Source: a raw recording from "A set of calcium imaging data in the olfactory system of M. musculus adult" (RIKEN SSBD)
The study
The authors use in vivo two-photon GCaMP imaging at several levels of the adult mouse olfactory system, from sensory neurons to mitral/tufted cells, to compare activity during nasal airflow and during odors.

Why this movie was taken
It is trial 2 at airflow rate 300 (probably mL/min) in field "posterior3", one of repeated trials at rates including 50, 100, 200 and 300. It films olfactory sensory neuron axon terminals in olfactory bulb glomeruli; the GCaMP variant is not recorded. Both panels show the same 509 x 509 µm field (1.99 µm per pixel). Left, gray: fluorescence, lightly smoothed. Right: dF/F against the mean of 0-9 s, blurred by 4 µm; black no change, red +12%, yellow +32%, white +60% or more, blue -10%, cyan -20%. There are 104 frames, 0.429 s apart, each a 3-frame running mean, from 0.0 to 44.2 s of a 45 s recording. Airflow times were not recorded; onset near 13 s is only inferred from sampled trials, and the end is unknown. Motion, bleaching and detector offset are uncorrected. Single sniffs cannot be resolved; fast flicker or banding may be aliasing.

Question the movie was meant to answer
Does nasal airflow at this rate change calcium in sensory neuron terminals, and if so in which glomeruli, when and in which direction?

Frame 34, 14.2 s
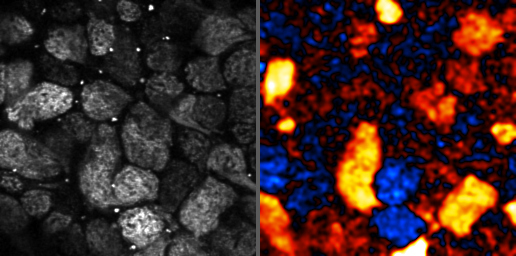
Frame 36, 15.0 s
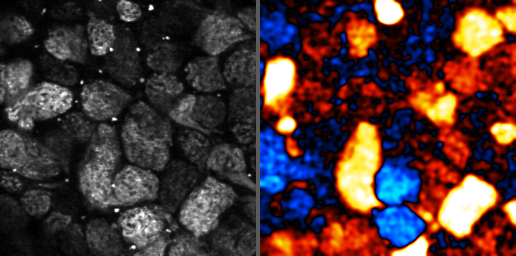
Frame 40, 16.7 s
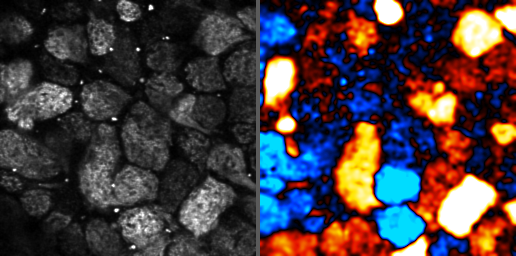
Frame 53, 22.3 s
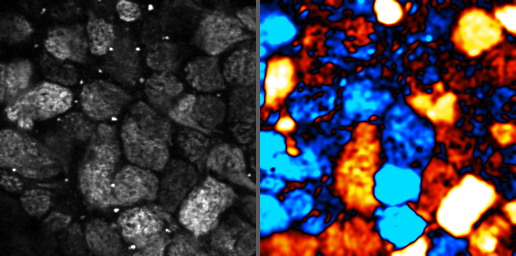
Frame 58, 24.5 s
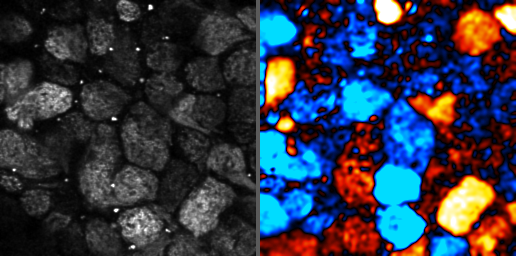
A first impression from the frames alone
Prompt, long suppression of two bright glomeruli could be airflow washing out a tonic ambient stimulus. Seen: the pair falls together from about 14 s, reaches 21-24% below rest by 16.7 s and 26-33% by 22.3 s, with sharp borders against a strongly excited neighbour, then recovers over seconds. The notes weigh presynaptic inhibition against reduced sensory neuron firing. Inference not yet considered: these channels may be held active at rest by odor in still nasal air (ambient or the animal's own), and flow may dilute it. That would explain high resting brightness, a slow deepening, slow return after flow ends, and the roughly 30% fall that the upper one also showed in the companion trial at rate 50, if washout saturates at low flow. Resting brightness may still reflect expression instead.

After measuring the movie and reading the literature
Nasal airflow quiets some smell-nerve endings
In one patch of mouse olfactory bulb, nasal airflow lowered the resting calcium signal of some smell-nerve endings by up to about 40% while raising it in others; in 3 of 30 outlined regions the deepest drop was about the same at every airflow rate filmed, and why it happens was not tested.

First, what is missing. No filtered-air, somatic or drug test exists in these movies, and the probable source paper could not be opened. The cause is therefore untested.

The fall itself is real. The upper bright glomerulus loses 41% and the lower 31% of resting signal by 23.2 s, starting near 14 s and recovering after about 23.4 s. The first reader's smaller figures are close to those from gamma-encoded grey. It is uniform within each glomerulus, beyond pre-onset variation, with drift of at most 0.4 px, and repeats in 5 of 5 further movies of the same field. Blurring and frame averaging cannot create sharp-edged changes of opposite sign.

The bright pair is not special. In this movie 9 of 30 regions fall and 9 of 30 rise by more than 10%, and brightness does not predict direction (rho -0.16, P = 0.40).

Rate dependence divides the suppressed regions. In 3 of 30 (the upper glomerulus, c100 and adjoining g20) the trough is about the same at every rate, roughly -28 to -40%. In c100 and g20 suppression during flow is actually weakest at high rates, and a dip after offset restores that trough. The simplest inference is a slow suppression near maximal at low flow, partly offset by rate-graded excitation. This holds without rate 50, where resting signal differs. But it is not general: the lower bright glomerulus roughly doubles its fall from rate 50 to 300, most other suppressed regions deepen too, and offset dips, present in 11 of 30 regions in all three rate-300 movies, are seen in 0 of 30 at rate 50 and 1 of 30 at rate 100. Adaptation could explain many of those.

Odour washout predicts saturation at low flow, met in 3 of 30 regions. Graded regions, an unchanged half-fall time and the absent brightness relation weigh against it; so, imperfectly, does a study in awake mice in which clean air did not significantly change basal glomerular activity. Inhibition scaled to field excitation fits those 3 regions badly, since mean excitation rises about nine-fold, but it could fit the graded ones; a local neighbour effect was not found. I favour loss of tonic sensory firing over presynaptic inhibition only modestly, with washout at 20%.

The nearest opened paper, PMC6768483, notes mild dorsal suppression of sensory input with pressure change; a 2013 paper says inhibited signals had not been seen in these terminals. New relative to those passages are the size of the fall and the rate-independent trough, in one field and presumably one mouse. The source paper may already report both.

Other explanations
1) Washout of a tonic odour (first reader), 20%. For: rate-independent trough in 3 of 30 regions; slow recovery. Against: lower and left glomeruli graded (-14 to -30%, -12 to -33%); most suppressed regions graded; half-fall time of the upper 1.7-2.1 s at all rates (weak, timing is coarse); brightness does not predict suppression in any of six movies; in awake mice clean air at 300 mL/min did not significantly change basal glomerular ratios (different sensor, mixed neurons, freely breathing).
2) Direct flow effect on sensory neurons (mechanical, drying, temperature, CO2), 35%. For: glomerulus-specific size and recovery, graded in most. No direct test.
3) Presynaptic GABA-B/D2 inhibition, 30%. For: suppression deepens with rate, as excitation does, in most suppressed regions. Against a version scaled to summed field excitation, for the 3 regions only: mean excitation rises 2.0 to 18-19% while the upper barely changes. Against local spread: non-excited regions show no link to excitation within about 100 um (rho +0.34, P = 0.09, n = 26 at rate 50; +0.05, P = 0.84, n = 19 at 300; weak test). PMC7335155 states GABA-B action is largely intraglomerular. A saturating or out-of-field drive is not excluded.
4) Adaptation or after-hyperpolarisation: could explain most offset dips, since they deepen with rate; cannot explain the upper, which has no preceding excitation.
5) Imaging or processing artefact, under 5% for the fall.
6) Contaminated or odorous air inhibiting receptors: not excluded.

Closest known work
Nearest opened: PMC6768483 (passages): OMP-GCaMP6f OSN glomeruli under clean air and vacuum; dorsal bulb shows 'mild response suppression' with pressure change, and most lateral glomeruli respond to clean air below breathing amplitude. Same: weaker OSN-input signal with odourless flow/pressure. Differs: wide-field, relative to room-air breathing. Left as new relative to passages read: sustained falls of up to about 40% below rest, and in 3 of 30 regions of one field a rate-independent trough.
PMC13116878 (opened): glomerulus-specific basal activity, lowered by nostril plugging; clean air no significant effect. Differs: Twitch-2B under synapsin promoter, awake.
PMC3578271 (passages): inhibited juxtaglomerular cells; says inhibited signals had never been observed in OSN terminal recordings as of 2013. Differs: odour, postsynaptic cells.
PMC3027679 (passages): deodorised flow in rat changed 12 of 45 mitral/tufted cells. Output cells.
PMC6597857 (passages): clean-air inhalation suppressed 21 of 231 superficial tufted and 2 of 89 mitral cells. Output cells.
PMC7335155 (passages): OSN mixture suppression and GABA-B/D2 caveat; not flow.
PMC12506969, PMC7378796, PMC11021479 (passages): no matching result in passages read.
PMC6596515 (Wu 2017, airflow patterns): not in the open collection. Iwata 2017: not opened.

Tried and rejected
Could processing produce it? Blur and the 3-frame mean smear timing but cannot create sharp-bordered falls of opposite sign; the gamma error changes size, not sign. Unknown black-level offset makes percentages in dim regions unreliable. Resting signal in 50_2 is 0.83 times that of 300_2 (range 0.55-1.13), compatible with a focal or alignment difference, so rate comparisons using 50 are weaker; trial order is unknown and confounded with rate.
General unmasking at offset was my first reading and is withdrawn: dips occur in 0 of 30 regions at rate 50 and 1 of 30 at 100, against 12-15 of 30 at 300.
Bright puncta as a flat reference failed: median -23.7%, 25% saturated, rings that themselves change; no evidence either way, so a slow field-wide loss is not separately excluded, though excited regions argue against it. Slow changes do remain: several regions end 5-12% below rest. Onset order not resolvable. Some recovery fits did not converge meaningfully and were not used. Segmentation splits some glomeruli and drops edge ones, so 30 regions are not 30 independent glomeruli.

